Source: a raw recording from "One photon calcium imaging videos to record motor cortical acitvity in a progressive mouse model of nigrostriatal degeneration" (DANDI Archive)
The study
The authors image primary motor cortex (M1) repeatedly in MitoPark mice, which progressively lose nigrostriatal dopamine neurons, and in controls, during a reach-to-grasp task. They ask how cortical activity and skilled movement relate to striatal dopamine decline.

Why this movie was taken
It is one of many recordings in this longitudinal collection, not chosen for its content. It shows control mouse ncb1907 at the 18-week age point, freely moving; reach times are not given. Virally delivered CaMKII-GCaMP6f reports calcium in excitatory neurons, listed as layer 5 intratelencephalic cells (brighter when calcium rises), viewed from the side through a prism lens with a head-mounted one-photon microscope. Left: fluorescence with out-of-focus glow; any blood vessels look dark. Right: same field, local dF/F above each pixel's 25th percentile, with field-wide changes removed (black -0.2%, white +3.0%); active neurons appear as bright spots, but vessel edges can show with motion or width changes. Recorded at 20 Hz, 7 raw frames averaged per frame (about 0.35 s); 171 frames, 0 to 59.45 s, taken late in a longer session. No motion or bleaching correction; scale not recorded; orientation may be rotated or mirrored.

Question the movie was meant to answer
Which places in the M1 field show calcium changes during this minute, when, and are they separate or simultaneous?

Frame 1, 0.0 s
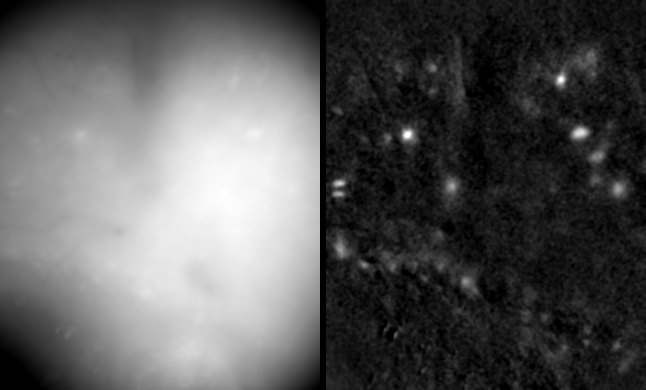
This field is a side-on view into the motor cortex of a control mouse, whose nigrostriatal dopamine supply should be intact. The labelled cells are excitatory neurons, listed as layer 5 intratelencephalic cells, which in general project to other cortical areas and to the striatum, helping link motor plans to the basal ganglia. When such a neuron fires, voltage-gated channels admit calcium, GCaMP6f binds it and brightens, and the signal decays over some hundreds of milliseconds after a brief burst, longer after sustained firing. Each spot therefore reports recent spiking, not single spikes. The movie asks whether these neurons act separately or together as the animal moves freely.

At this moment a sparse subset is already active: a handful of compact, soma-sized spots stand well above their own baselines, scattered on both sides of a dark streak that is probably a blood vessel, while most of the field is quiet. Their scatter suggests individual cells rather than one active patch. Softer spots probably are deeper, out-of-focus cells or neuropil. A weaker, beaded band borders the dimmer tissue and could be several cells or a shifting edge; the paired stripes at the field margin and the ripple in the dim tissue may reflect motion. One frame cannot show when these cells began firing.

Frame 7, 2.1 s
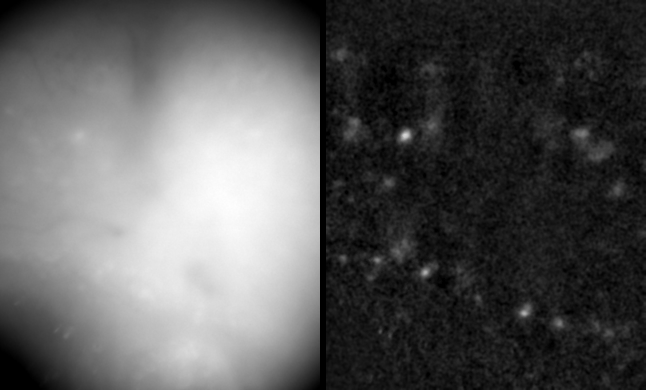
The active set turns over within two seconds: some neurons shed their calcium while others begin to fire, so activity is staggered rather than one shared event. The cell near the lower end of the probable vessel fades almost to baseline by about 1.4 s, and the small one in the upper field beyond it is still partly lit then but weak by 2.1 s, as expected when spiking stops and calcium is pumped out and buffered. The bright cell on the vessel's other side loses only about a fifth of its signal, so it is probably still firing.

Meanwhile, compact spots rise at different times along the border with the dimmer tissue: one near 1.0 s, another farther along at about 1.4 s, and a weaker neighbour by 2.1 s. This favours separate cells over a shifting edge there. Diffuse patches that emerge from about 1.7 s could be out-of-focus cells or neuropil. The paired marginal sites fade smoothly in place, much like the neurons, which weakens my motion reading. What the mouse was doing is unknown.

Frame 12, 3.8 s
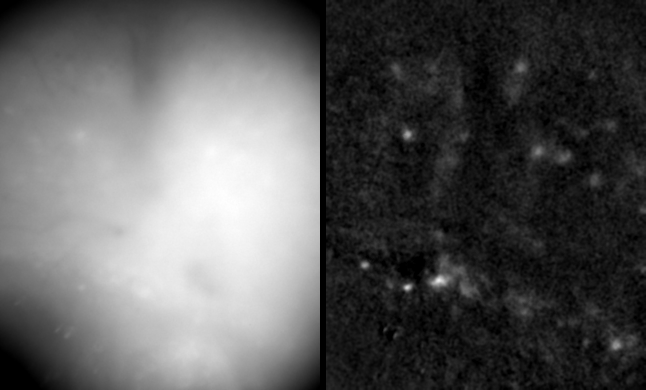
Away from the border, the relay among M1 neurons continues. A neuron beside the long-active cell next to the probable vessel rises at 2.8 s, peaks near 3.1 s and falls by 3.5 s, consistent with a short burst followed by calcium clearance. The long-active cell dims only slowly, suggesting continued firing. Across the vessel, one cell peaks near 3.1 s as earlier ones fade, then two neighbours rise by 3.5 s. Their overlap could reflect shared input, but one episode cannot show that.

The border is less clear. Two earlier spots there fade, but from 2.8 s a dark patch deepens beside a brightening cluster, next to fine dark lines in raw fluorescence that are probably small vessels. At 3.5 s the larger vessel darkens between paler flanks, and small rods in the dim tissue, bright throughout in raw fluorescence, become bright-dark pairs. Together these show slight tissue displacement, probably with the animal's movement, though a vessel may also have changed width. Only some border spots are therefore likely to be firing cells. The paired marginal sites stay at baseline through this shift, so displacement alone does not light them.

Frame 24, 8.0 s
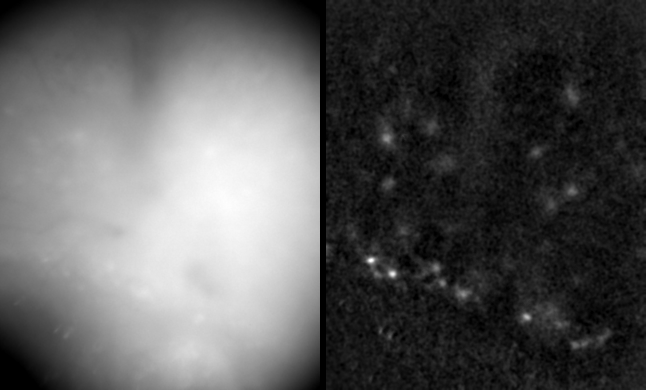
M1 activity thins to a lull near 5.9 s, then a different set of neurons takes over. The long-active cell beside the probable vessel gradually loses its calcium and is almost at baseline by 6.6 s. Across the vessel, one of the two neighbours seen at 3.8 s brightens to a peak near 5.2 s, while its partner fades. That split weakens the shared-input idea. The survivor's decline to 8.0 s is too slow for GCaMP6f clearance after one brief burst, so it probably keeps firing at a falling rate.

On the first side, two adjacent cells act in turn: one is up at 6.6 s, the other flares at 7.3 s and is dim by 8.0 s, when a third rises nearby. Handovers like these favour separate activity.

The border is ambiguous. Streaks along the vessel and border at 5.2 s suggest movement. The beaded row at 8.0 s lights over much of the border together, and could combine firing with displacement of bright cells.

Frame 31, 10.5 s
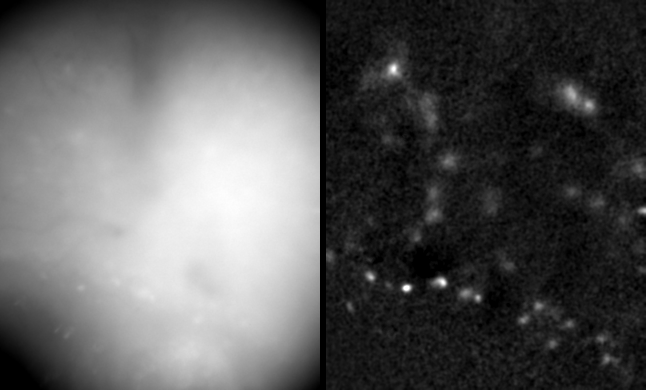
M1 recruitment builds again, with neurons joining at staggered times. Across the probable vessel, the upper cell, already weakly active around 7-8 s, gains calcium again from 8.7 s, and an immediate neighbour joins by 9.8 s. Both stay bright to 10.5 s, suggesting repeated firing and perhaps shared input. On the first side, one neuron peaks at 8.4 s and fades, while another nearer the top of the field climbs after 8.7 s and holds. A brief, dim cell beside the vessel's lower end is up at 9.8 s and already waning at 10.1 s.

By 10.5 s, a loose file of soft spots runs from the upper field toward the border. It could be several neurons or partly in-focus dendrites; its soft outline cannot decide.

Along the border, different beads now dominate, some visible in raw fluorescence. One compact border cell climbs from 8.4 s to a strong signal by 9.1 s and holds it, probably firing repeatedly. By 10.5 s the tissue is back near its usual position and several beads remain bright, which favours firing in part of the row. The adjacent dark patch, deep by 9.8 s, lies by fine dark lines in raw fluorescence and could still reflect a vessel or focus change.

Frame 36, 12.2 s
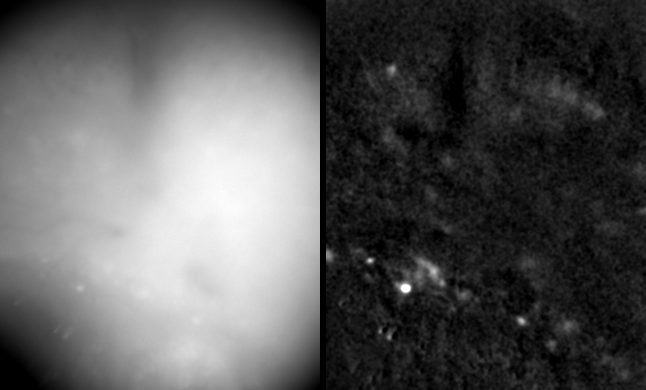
Most of the recruited neurons fall quiet together, while a few cells at the border hold or gain calcium. The soft file holds to 10.8 s, then fades almost entirely by 11.5 s, with one middle spot lingering to about 11.9 s. A fall over some 0.7 s fits calcium clearance after firing stops. The near-common decline could mean these cells lost a shared drive, or that they are parts of one process. The pair across the probable vessel and the upper cell on the first side decline more gradually, so their firing probably tapers.

The compact border neuron that has been bright since about 9 s sags by 11.5 s, then climbs again to its strongest signal so far by 12.2 s. It stays compact and in place and shows in raw fluorescence, which favours real, repeated firing. Another farther along peaks near 11.5-11.9 s.

Tissue displacement or a focus change may contribute: from 11.2 s bright-dark pairs appear in the dim tissue, the vessel then darkens, and an oblique streak brightens beside the active border cell. That streak could be a process or a shifted edge, and some of the fading elsewhere may be optical.

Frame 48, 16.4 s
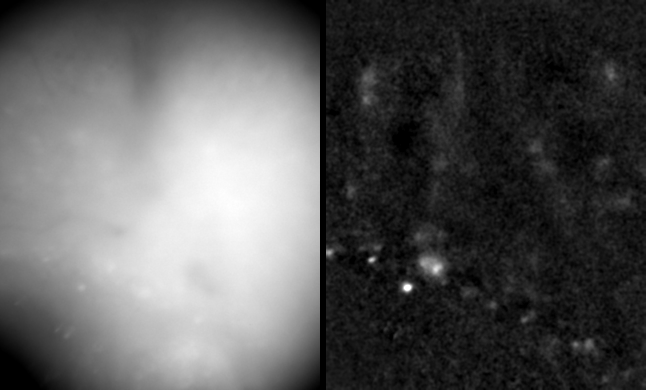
M1 activity returns to staggered firing by single neurons, while two adjacent border sites stay active for most of the four seconds. The compact border cell remains well above baseline, dips by 15.7 s and brightens again by 16.4 s. GCaMP6f would clear sooner after one brief burst, so this cell probably fires repeatedly. It also stays bright while the bright-dark pairs nearly vanish around 14-15 s, which supports real calcium over displacement.

Its neighbour, the oblique streak at 12.2 s, becomes a compact spot by 12.9 s, fades, then returns broader at 16.4 s. That favours an active cell or overlapping cells over a shifted edge alone. The near-joint rebound could reflect shared input, although a pale streak near the vessel leaves focus change possible.

Midfield, one neuron is active at 12.9-13.6 s, then another just above it peaks near 15.0 s. Across the vessel, one upper cell fades by 14.3 s, and a different one appears by 15.7 s. These handovers again suggest separate firing.

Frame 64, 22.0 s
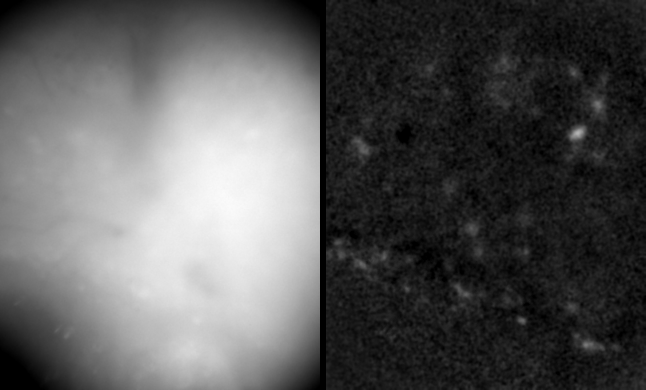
The active set in M1 shifts from the long-lasting border pair to other border sites and then to the deeper field. The compact border cell drops by about a third by 17.5 s, holds that level to 19.6 s, then halves by 21.0 s, while its broader neighbour fades by 20.3 s. The plateau is too long for clearance after one burst, so firing probably continues before it tapers.

On the same side of the vessel, one neuron is bright at 17.5 s, dim at 18.2 s and almost gone by 19.2 s, consistent with a brief burst; neighbours then rise. Farther along the border, another cell flares at 18.2 s and fades within about a second, though oblique elongation of the beads hints at movement.

Across the vessel, a site at the far end of the border peaks near 20.3 s, then declines. As the border dims, an upper neuron, quiet at 21.0 s, lights by 22.0 s and shows in raw fluorescence, with a weaker neighbour above. Such onsets favour separate firing.

In raw fluorescence the whole field brightens by about 1% near 20 s, then falls about 1% below its usual level by 21.7 s. Shared neuropil calcium, blood volume or movement could each cause this. The persistent dark spot sits where the long-active neuron was bright in the opening seconds, so it is probably that cell in a low-calcium state.

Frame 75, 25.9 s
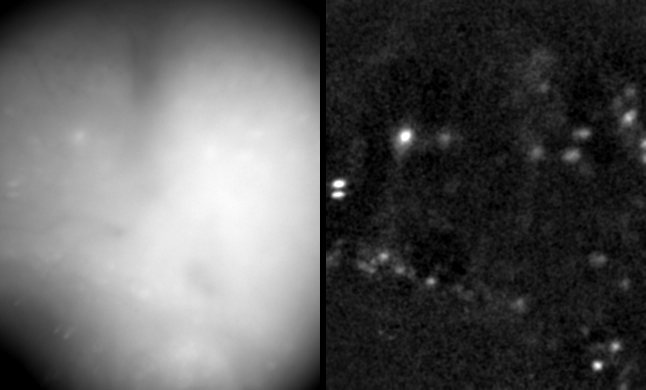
M1 neurons on both sides of the probable vessel become active in overlapping but offset bouts. Across the vessel, the upper neuron keeps gaining calcium from 22.0 s to a peak near 24.1 s, and its immediate neighbour below joins by 22.7 s and nearly matches it by about 24.5 s. Both then decline, the first faster. Shared input may help recruit them, but their firing is not identical.

On the first side, a neuron rises by 23.4 s, loses about a third of its signal by 25.2 s, then surges at 25.9 s and shows in raw fluorescence, so it probably fires again. It emerges exactly where the dark spot was, which supports reading that spot as this cell at low calcium. A cell beside the vessel's lower end is up at 23.4-23.8 s and much weaker by 24.5 s, consistent with a brief burst.

The paired marginal sites dip at 24.5 s and rebound strongly without obvious dark partners, favouring calcium over motion. Their close synchrony leaves open two coupled cells or one doubled image.

Near 23.8 s these sites, the first-side neuron, the upper neuron and the cell by the vessel's lower end are active together, as they were at the start. A loosely shared ensemble may therefore recur, though one repeat is weak evidence.

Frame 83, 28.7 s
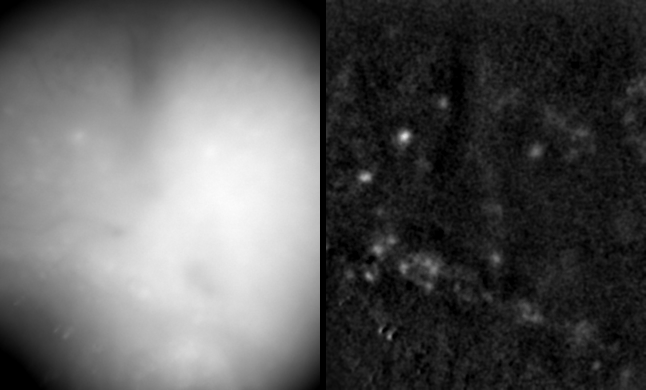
M1 activity shifts from a broadly scattered set to a few persistent neurons and a newly active border. The first-side neuron that surged peaks around 26.2-26.6 s and tapers through 28.7 s, too slowly for calcium clearance after one brief burst, so it probably keeps firing. Across the probable vessel, a weakly active neuron surges by 26.9 s, shows in raw fluorescence and declines gradually.

The paired marginal sites lose about half their signal together by 26.9 s and are nearly gone by 28.7 s, so one doubled source remains possible. Just inside them, a separate site rises as a compact spot by 28.7 s. A border cell flares abruptly by 26.9 s, holds to about 27.6 s and wanes, while a neighbouring border cluster builds from 27.6 s into several spots. This handover favours separate firing.

Displacement complicates the border: dim-tissue ripples appear at 26.9 s, and by 28.3 s the pale flank has switched sides of the vessel as the tissue shifts back the other way. Focus change could therefore contribute to the diffuse cluster and the distant cells' fading.

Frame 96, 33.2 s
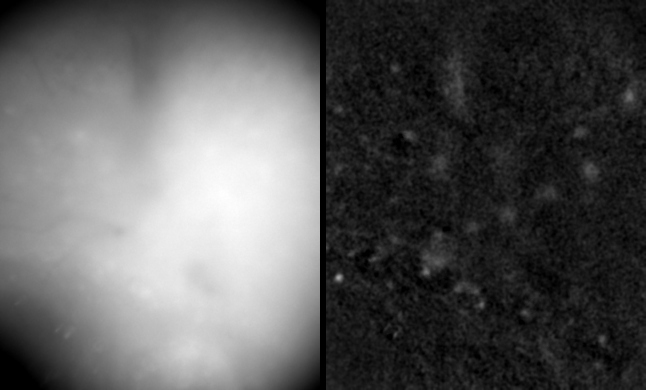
M1 recruits a broad set of neurons on both sides of the probable vessel, then falls into a lull. Across the vessel, three cells gain calcium by 29.4 s and peak together near 30.1 s. Their near-joint rise could reflect shared input, but they part afterwards: one soft, round cell is nearly gone by 31.8 s, as after a short burst, while its neighbour and the bright upper cell fade slowly, probably with continued firing.

On the first side, a cell near the vessel flares at 30.1 s as the earlier persistent neuron tapers. Another cell, quiet at 30.8 s, is bright at 31.8 s and dim by 32.5 s, so separate firing continues within the general decline.

The diffuse border cluster of 28.7 s gives way to compact spots by 29.4 s, suggesting that focus or displacement contributed to its spread. By 33.2 s the vessel turns pale and dark partners appear beside several spots, so tissue has probably shifted again; the weak, soft sites then are uncertain evidence of firing.

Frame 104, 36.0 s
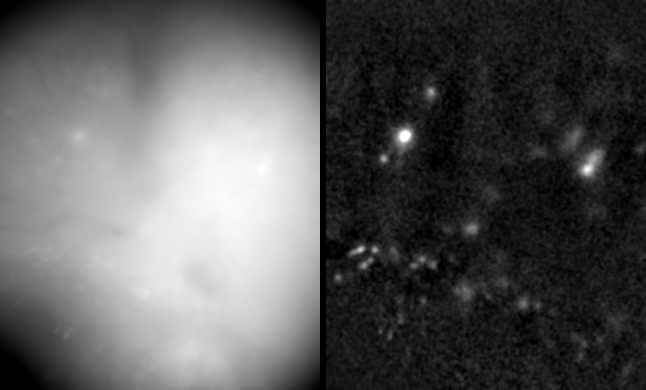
M1 leaves the lull as activity passes from the border to deeper neurons on both sides of the probable vessel. By 34.3 s much of the border row brightens together, just as the vessel loses its pale streak, so tissue settling back into place may contribute. The beads then diverge: a pair farther along peaks near 34.6 s, while another bead in the main row emerges at 35.0 s. Compact spots in raw fluorescence also favour firing in at least some cells.

As the border wanes, two first-side neighbours gain calcium at 35.0 s. The lower one leads, then fades by 36.0 s, as after a brief burst; the upper one surges and probably keeps firing. It is visible in raw fluorescence and lacks the dark partner seen at its position at 33.2 s, so calcium explains this rise better than displacement.

Across the vessel, a modestly active cell surges from 35.7 s, and an adjoining site brightens by 36.0 s, perhaps through shared input or as part of the same cell. The overlapping but offset rises favour staggered recruitment.

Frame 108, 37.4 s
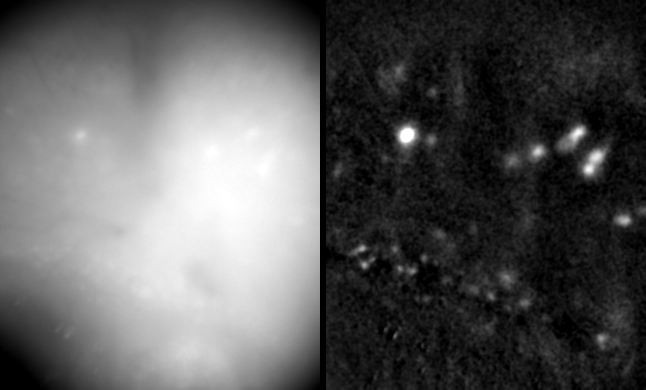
M1 neurons across the probable vessel are recruited as a cluster, with staggered onsets, while several other cells quieten. The cell that surged at 35.7 s stays active, and its adjoining site catches up by 36.7 s. Two peaks whose balance changes favour two neighbouring cells over the single cell I left open. An elongated site above them builds steadily to 37.4 s, a compact cell toward the vessel climbs from 36.4 s, and a softer one follows by 36.7 s. Several are visible in raw fluorescence, so calcium rises are likely; their gradual, overlapping climbs suggest continued firing, perhaps under shared drive.

On the first side, the upper active neuron keeps its calcium high, while cells above and below it fade, so activity there remains cell-specific.

Much of the border dims. Bright-dark pairs at the margin and a pale streak by the vessel at 37.4 s, with a slight common shift of bright cells, suggest tissue movement, so that dimming may be partly optical.

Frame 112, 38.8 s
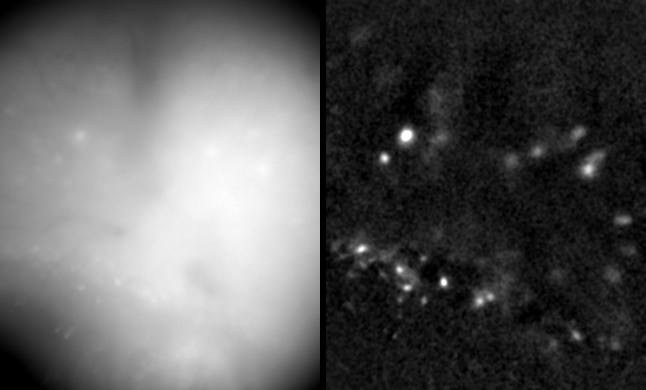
M1 activity shifts back toward the border as much of the cluster across the probable vessel winds down. Its members follow different courses: the elongated site fades steadily, while the softer cell nearest the vessel holds until 38.5 s before dropping. In the adjoining pair, the upper cell falls throughout, but the lower one dips to about 38.5 s and brightens again by 38.8 s, probably with renewed firing, which strengthens the case for two neurons. Any shared drive therefore does not set a common end to firing.

On the first side, the persistent neuron stays well above baseline, so it probably keeps firing. Its smaller lower neighbour, which had fired at 35 s and was barely active at 38.5 s, lights abruptly by 38.8 s, as expected from a new burst.

Several border sites brighten from 38.1 s. A close pair peaks near 38.5 s, while one compact cell keeps climbing to 38.8 s and shows in raw fluorescence, favouring real, staggered firing. The bright-dark pairs in the dim tissue weaken meanwhile, so tissue settling back may contribute to the joint rise. A faint filament beside the pair at 38.1 s could be a neurite or a shifted edge.

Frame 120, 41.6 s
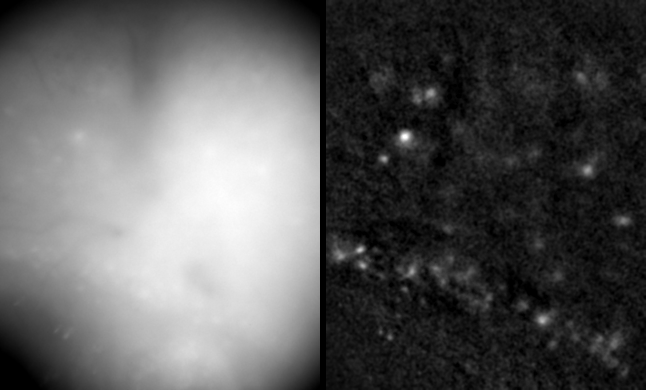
M1 recruits the border broadly while several deeper neurons fire again. The number of active border sites peaks around 39.2-40.2 s, when the tissue is nearly still, so much of that row is probably firing rather than shifting. The compact border cell meanwhile decays from 38.8 s.

On the first side, the small cell that lit at 38.8 s stays near its peak from 39.2 to about 40.2 s, then falls to about half by 41.6 s. This bout outlasts clearance after one brief burst, so it probably fired repeatedly. The persistent neuron beside it tapers more slowly. Above them, a pair gains calcium from 40.2 s: one member leads at 40.6 s, then the other overtakes it by 41.6 s, favouring two cells. A softer site toward the vessel peaks at 40.6 s and drops by 41.3 s.

Across the vessel, part of the earlier cluster rekindles: the lower cell of the adjoining pair and the soft cell nearest the vessel both peak again near 39.5 s, and a cell deeper on that side near 40.2 s. All then fade. Their neighbours keep declining, so the renewed firing is selective.

At 41.6 s much of the border turns diffuse beside a dark band as the tissue shifts, so displacement or focus change probably contributes. One distal border site, weak at 40.6 s, stays compact and brightens, making firing plausible there.

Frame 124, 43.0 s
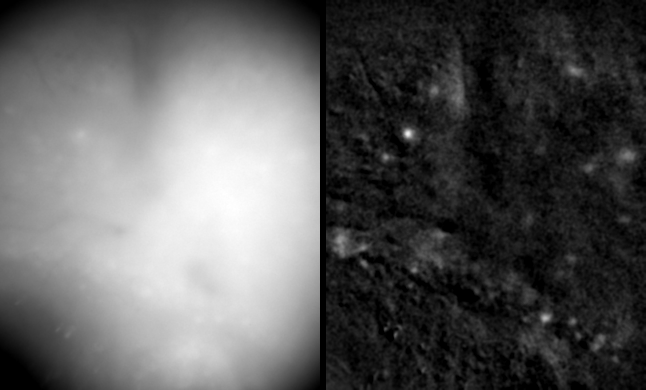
M1 keeps a few neurons firing as several neighbours wind down, then the tissue shifts abruptly. On the first side, the upper pair splits: one member keeps fading and is weak by 42.3 s, while the other is still at its peak then and falls by 43.0 s, strengthening the case for two cells. The persistent neuron stays well above baseline throughout, so it probably still fires. At the border, a blurred site becomes a compact spot at 42.0 s and weakens by 42.7 s. This could be a brief burst, though refocusing may contribute. The distal border cell stays bright to 42.7 s, supporting the firing suggested earlier, then drops to about half as the tissue moves, so that last fall may be partly optical.

By 43.0 s the bright cells are displaced slightly together, the vessel gains a pale flank on one side and darkens on the other, and the dim tissue ripples. This favours displacement, probably from the mouse's movement, over vessel dilation, and makes the broad border patches poor evidence of firing. Across the vessel, a site that glows softly at 42.7 s becomes brighter and rounder; calcium may be rising there, but its timing leaves motion possible.

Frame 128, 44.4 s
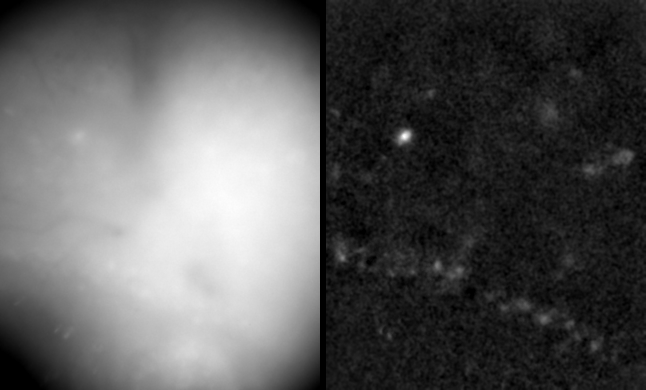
M1 returns to sparse, staggered firing as the tissue settles: by 43.7 s the vessel's pale flank and the ripples are gone, which supports displacement at 43.0 s. The broad border patches shrink with them, so much of that glow was probably optical. At 44.4 s two compact border spots emerge where one patch had been, plausibly cells starting to fire.

The persistent first-side neuron brightens by 43.7 s and stays high, dimming only slightly by 44.4 s, so it probably fires again; its elongated outline may include a process or an adjoining cell. Its smaller neighbour fades almost completely. Near the vessel's lower end, one soft site is up at 43.4-43.7 s and another at 43.7-44.1 s. Both are brief and offset, as if two out-of-focus cells fired short bursts.

Across the vessel, the round site stays bright until 43.7 s, outlasting the shift and favouring calcium, then wanes, while its weaker neighbour holds.

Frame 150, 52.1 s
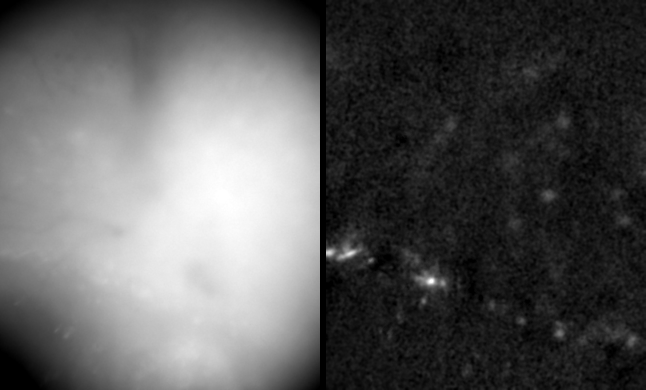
M1 activity passes from the long-active first-side neuron to other neurons near and across the probable vessel and to a changing set of border sites. The first-side neuron loses its calcium over several seconds, from bright at 44.4 s to weak at 48.3 s and near baseline only by about 52 s, so its firing probably tapered before stopping. As it fades, a round, soft neighbour nearer the vessel flares to a peak at 47.6 s and is dim by 48.6 s, as after a short burst.

Across the vessel, the earlier active pair is quiet by 45.8 s. Several softer neurons are up at 48.3-49.0 s and fade by 49.7 s, perhaps reflecting brief shared input. Only one flares again, peaking near 51 s, so any shared drive does not dictate each cell's later firing.

The border glow at 45.8-46.9 s is diffuse beside a dark patch while the tissue is shifted, so displacement or focus change probably contributes. One compact border cell then stays in place from 48.3 to 50.7 s, favouring repeated firing, and is dim by 52.1 s. A different site then brightens abruptly, with a sharp streak farther along the border. The tissue is almost still at that moment, so firing is the likelier reading; the streak could be a process or close-set cells.

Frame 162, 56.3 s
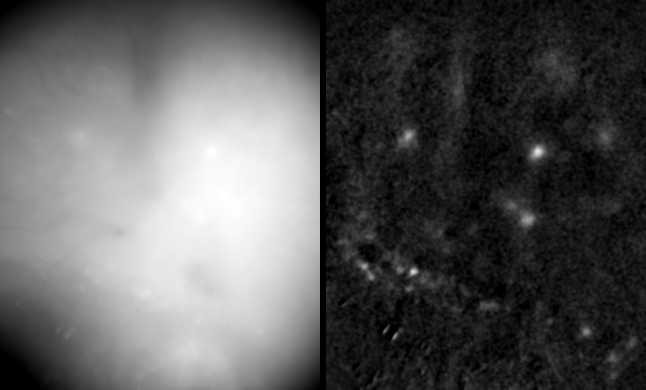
M1 activity moves from the border to neurons on both sides of the probable vessel. The border streak of 52.1 s and the bright site beside it both fade in place over about a second while the tissue stays nearly still, as calcium clears after firing. A neighbouring bead then takes over by 53.5 s. By 54.2-54.9 s the row resolves into separate beads whose relative brightness changes, favouring firing by several cells before most fade.

In the tissue with stronger raw fluorescence, one neuron is up at 54.2-54.9 s and quiet by 55.6 s, while its immediate neighbour climbs steadily to 56.3 s and probably fires repeatedly. A lower cell follows from 55.6 s, then a softer neighbour that had glowed alone at 54.2 s, so these are probably two cells. On the vessel's other side, the neuron that was active for much of 35-48 s gains calcium again from 56.0 s, at the place where a dark spot, probably its low-calcium state, sat at 53.5-54.9 s.

Bright-dark pairs in the dim tissue from 55.6 s and a pale streak by the vessel at 56.3 s show the tissue starting to shift, so the latest border changes are less certain.

